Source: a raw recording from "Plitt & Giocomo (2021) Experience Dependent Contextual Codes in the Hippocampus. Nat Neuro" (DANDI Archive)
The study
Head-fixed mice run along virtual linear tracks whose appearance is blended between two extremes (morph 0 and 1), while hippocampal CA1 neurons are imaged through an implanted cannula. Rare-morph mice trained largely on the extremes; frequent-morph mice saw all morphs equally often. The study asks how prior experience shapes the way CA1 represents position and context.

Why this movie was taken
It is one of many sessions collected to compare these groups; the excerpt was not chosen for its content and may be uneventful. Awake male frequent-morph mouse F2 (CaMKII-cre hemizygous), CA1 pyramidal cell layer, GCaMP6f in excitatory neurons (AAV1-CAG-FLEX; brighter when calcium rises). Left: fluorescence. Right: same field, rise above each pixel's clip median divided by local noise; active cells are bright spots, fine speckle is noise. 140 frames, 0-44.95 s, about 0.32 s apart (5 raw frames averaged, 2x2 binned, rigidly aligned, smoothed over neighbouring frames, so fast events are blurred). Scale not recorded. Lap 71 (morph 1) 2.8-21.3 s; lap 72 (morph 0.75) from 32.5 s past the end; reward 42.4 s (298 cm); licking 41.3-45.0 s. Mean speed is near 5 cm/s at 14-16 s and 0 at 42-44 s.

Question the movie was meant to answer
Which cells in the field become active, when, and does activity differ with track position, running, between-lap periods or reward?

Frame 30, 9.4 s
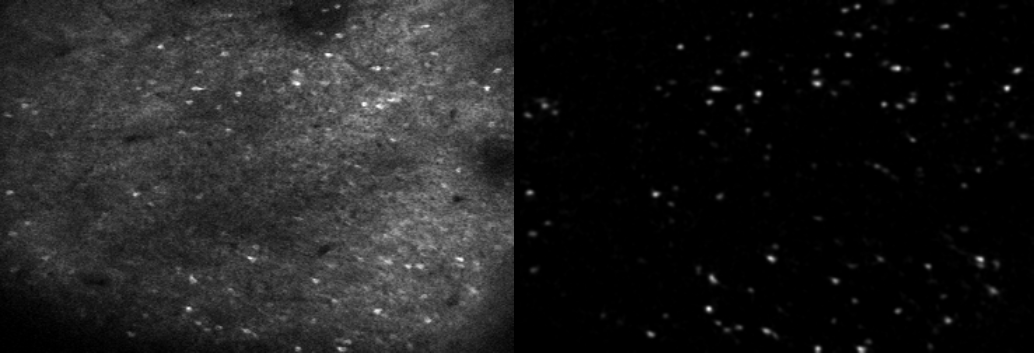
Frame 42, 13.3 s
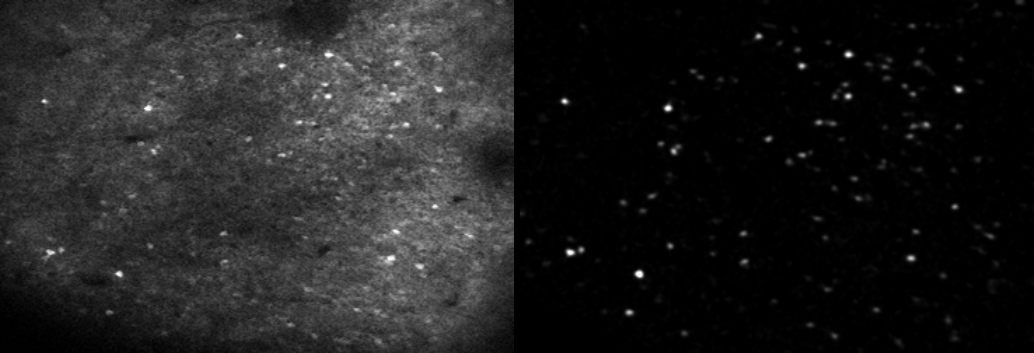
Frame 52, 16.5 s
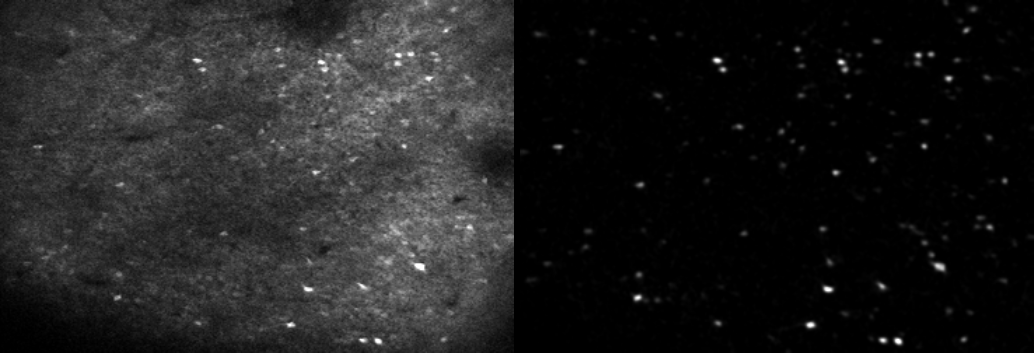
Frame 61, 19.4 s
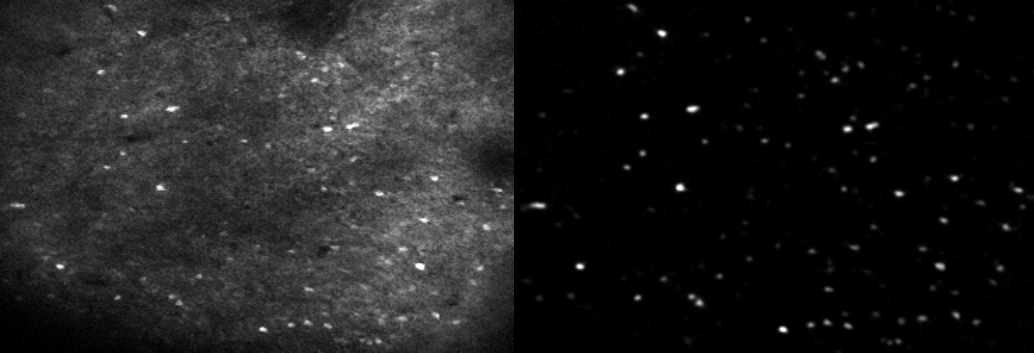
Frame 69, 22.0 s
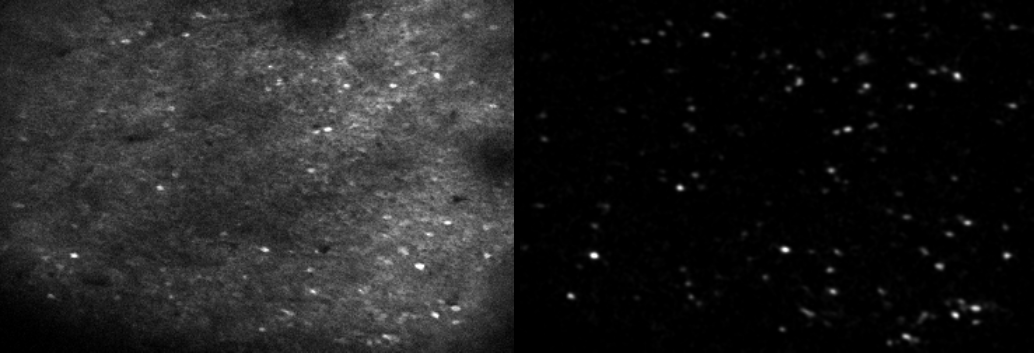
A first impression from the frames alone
Slowing in mid-track coincides with a burst of recruitment, then a near stall of turnover without reward. Notes and frames: about 39 cells switch on at 13.6-14.2 s, twice the usual rate, and replace most of the set bright at 13.3 s. Few new cells follow to 16.2 s, while the mouse advances only about 2 cm between 14 and 16 s. Established: place-cell firing drops during immobility inside a field. That explains the stall but not the burst before it. Inference: deceleration itself, or a brief change of hippocampal state, may recruit a one-off cohort. A cluster of place fields where the mouse happened to slow, or tissue movement during braking, could also do it.

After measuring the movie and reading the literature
Fewer new cells light up when mouse stalls
When the mouse almost stopped in mid-track without reward, few new hippocampal cells switched on for about a second, as they also did in the six other two-second periods of near-zero progress measured in this and three other clips; the burst just before was not exceptional and did not recur reliably before other stops.

The test this claim most needs, the same cells passing the same place repeatedly without slowing, cannot be run here; the nearest substitute was inconclusive. The proposed burst triggered by braking came out negative across stops.

CA1 place cells fire in turn as a mouse crosses their fields, so new cells should stop joining when it stops advancing. The reader saw a burst and then a stall near 325 cm of lap 71 and suggested that braking recruits a cohort.

I segmented 972 candidate cells and counted calcium onsets. The stall is real: 10 onsets in four frames (14.6-15.5 s) where 38 are typical, lower than any window in 2000 shift shuffles at each of three thresholds. It is brief, ending near 15.9 s, and most lit cells stay lit (73 against a mean of 91.5).

The burst, 60 onsets from 60 cells, is 1.6 times the mean. It is marginal against chance (p = 0.05, 0.07, 0.52 by threshold) and, by summed slope, smaller than events near 28, 40 and 42 s. Across ten stops in five movies the rate just before stopping is 0.95 of mean (p = 0.55 for an excess), exceeding 1.5 in two of ten. A burst does precede both stops in this clip, which is the best point for the reader's idea.

The fall is more general. All seven two-second bins with 5 cm or less of progress, in four of five movies, are below their movie's mean. Rates 2-4 s after stops are 0.60 of mean (p = 0.003), but the immediate fall is not significant (p = 0.06). Some results go against simple position-driven turnover: in this clip onset rate does not follow distance (rho -0.14) or speed (rho 0.03), and only R3 shows a strong relation.

The same field was found in another session of this mouse. Of 52 matched burst cells, six onsets fell at 300-350 cm of lap 83 (2.8 expected; permutation p = 0.07) and none on lap 84. Cells recurred too little by position to decide.

Could processing produce it? Five-frame averaging and neighbour smoothing blur timing by a few tenths of a second and cannot resolve synchrony; they would soften a stall, not create one. Cells were chosen by their peaks within this clip, and the stop was picked after viewing, so the burst's p values are optimistic. Shift and texture are stable, though background dims slightly; small axial motion is not excluded.

The nearest paper opened, PMC6435325, reports higher CA1 calcium event rates in running than quiet wakefulness. Nothing new is established beyond this. Place fields as the cause remain an inference. The source paper could not be opened.

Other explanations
1. Deceleration or a state change recruits a one-off cohort (about 10%). For: timing; a burst also precedes the rewarded stop at 42 s; 6 of 10 stops have a rate above mean just before. Against: mean 0.95, above 1.5x in 2 of 10 (both unrewarded-type timing not controlled), permutation p = 0.55, and 0.86 over 8 stops without this clip. Braking time is known only from 2 s means.

2. Denser fields in the rewarded stretch or reward approach (about 15%; could add to the best reading). For: 325 cm lies among recorded reward positions (237-380 cm); over-representation near reward is in print; 52 of 60 burst cells were matched in rec_15970258 (same field, median-image correlation 0.72), with 6 onsets at 300-350 cm of lap 83 against 2.8 expected. Against: permutation p = 0.07 for lap 83, p = 0.51 and 0 onsets at 300-350 cm for same-morph lap 84; no licking on lap 71.

3. Tissue movement (about 5%). For: weak clip-wide correlation with shift change and slight dimming in the stall. Against: no visible displacement, stable texture, separate somata staying lit for seconds. Small axial motion is not excluded.

4. Ripple or other state event (about 5%): untestable without field potential. One study found lower somatic calcium around ripples.

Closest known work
Nearest: PMC6435325 (passages opened): CA1 calcium event rates are higher in running (>3 cm/s) than in quiet wakefulness. Same: fewer calcium events without progress. Differs: freely moving, rest in a sleep box, one-photon. Left as new: nothing established, only the timescale of a brief mid-track stall in one lap.

PMC13400744 (passages opened): head-fixed CA1 place cells still encode location in immobility, a subset firing more at behavioural state transitions. Same: cells holding activity while still. Differs: imposed brake, electrophysiology, no test of voluntary braking in the passages read.

PMC12229899 (passages opened): reward-relative cells over-represent about 50 cm before to 70 cm after the reward zone; some follow the speed profile. Differs: many laps, hidden zones.

PMC9636178 (passages opened): fields accumulate near reward; mice slow on approach. Differs: fixed reward site.

PMC5576488 (passages opened): continuous CA1 spatial representation across movement and immobility, in rats.

PMC12712063 (passages opened): population responses weaker at spontaneous mid-trial run onsets than at trial-start runs. Related only.

PMC12229891 (searched; no match for the words used): goal-referenced place cells, known here from its abstract.

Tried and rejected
Decisive test not possible: same cells, same position, no slowing, over many laps. The nearest substitute, rec_15970258 (880 of 972 cells placed, median local correlation 0.82), had too little position recurrence: diagonal population-vector correlations 0.00-0.07. Onset pairs from different laps fell within 25 cm no more often than shuffled, 0 of 4 lap pairs above the null 95%. One group near the track start recurred clearly (z 3.9 and 3.8 in laps 84 and 72, but 0.5 in lap 83), so the method can detect recurrence but did so for only 1 of the 14 windows clearly.

Burst cells are not unusually one-off: 37 of 60 (62%) have other onsets, against 40-63% in six other windows. They were also slightly raised at 24.5-26.5 s in rec_15970258 (p = 0.047, uncorrected among ten windows).

Last part of a check ended in an error after the values used had printed.

Onset rate and speed in 2 s bins: significant only in R3 (rho 0.86). Rate at 6 cm/s or less over rate above 20 cm/s: 0.78, 0.70, 1.06, 0.90, 0.22 in the five movies, so slow speed alone does not always reduce it.

A general pre-stop burst: not found.

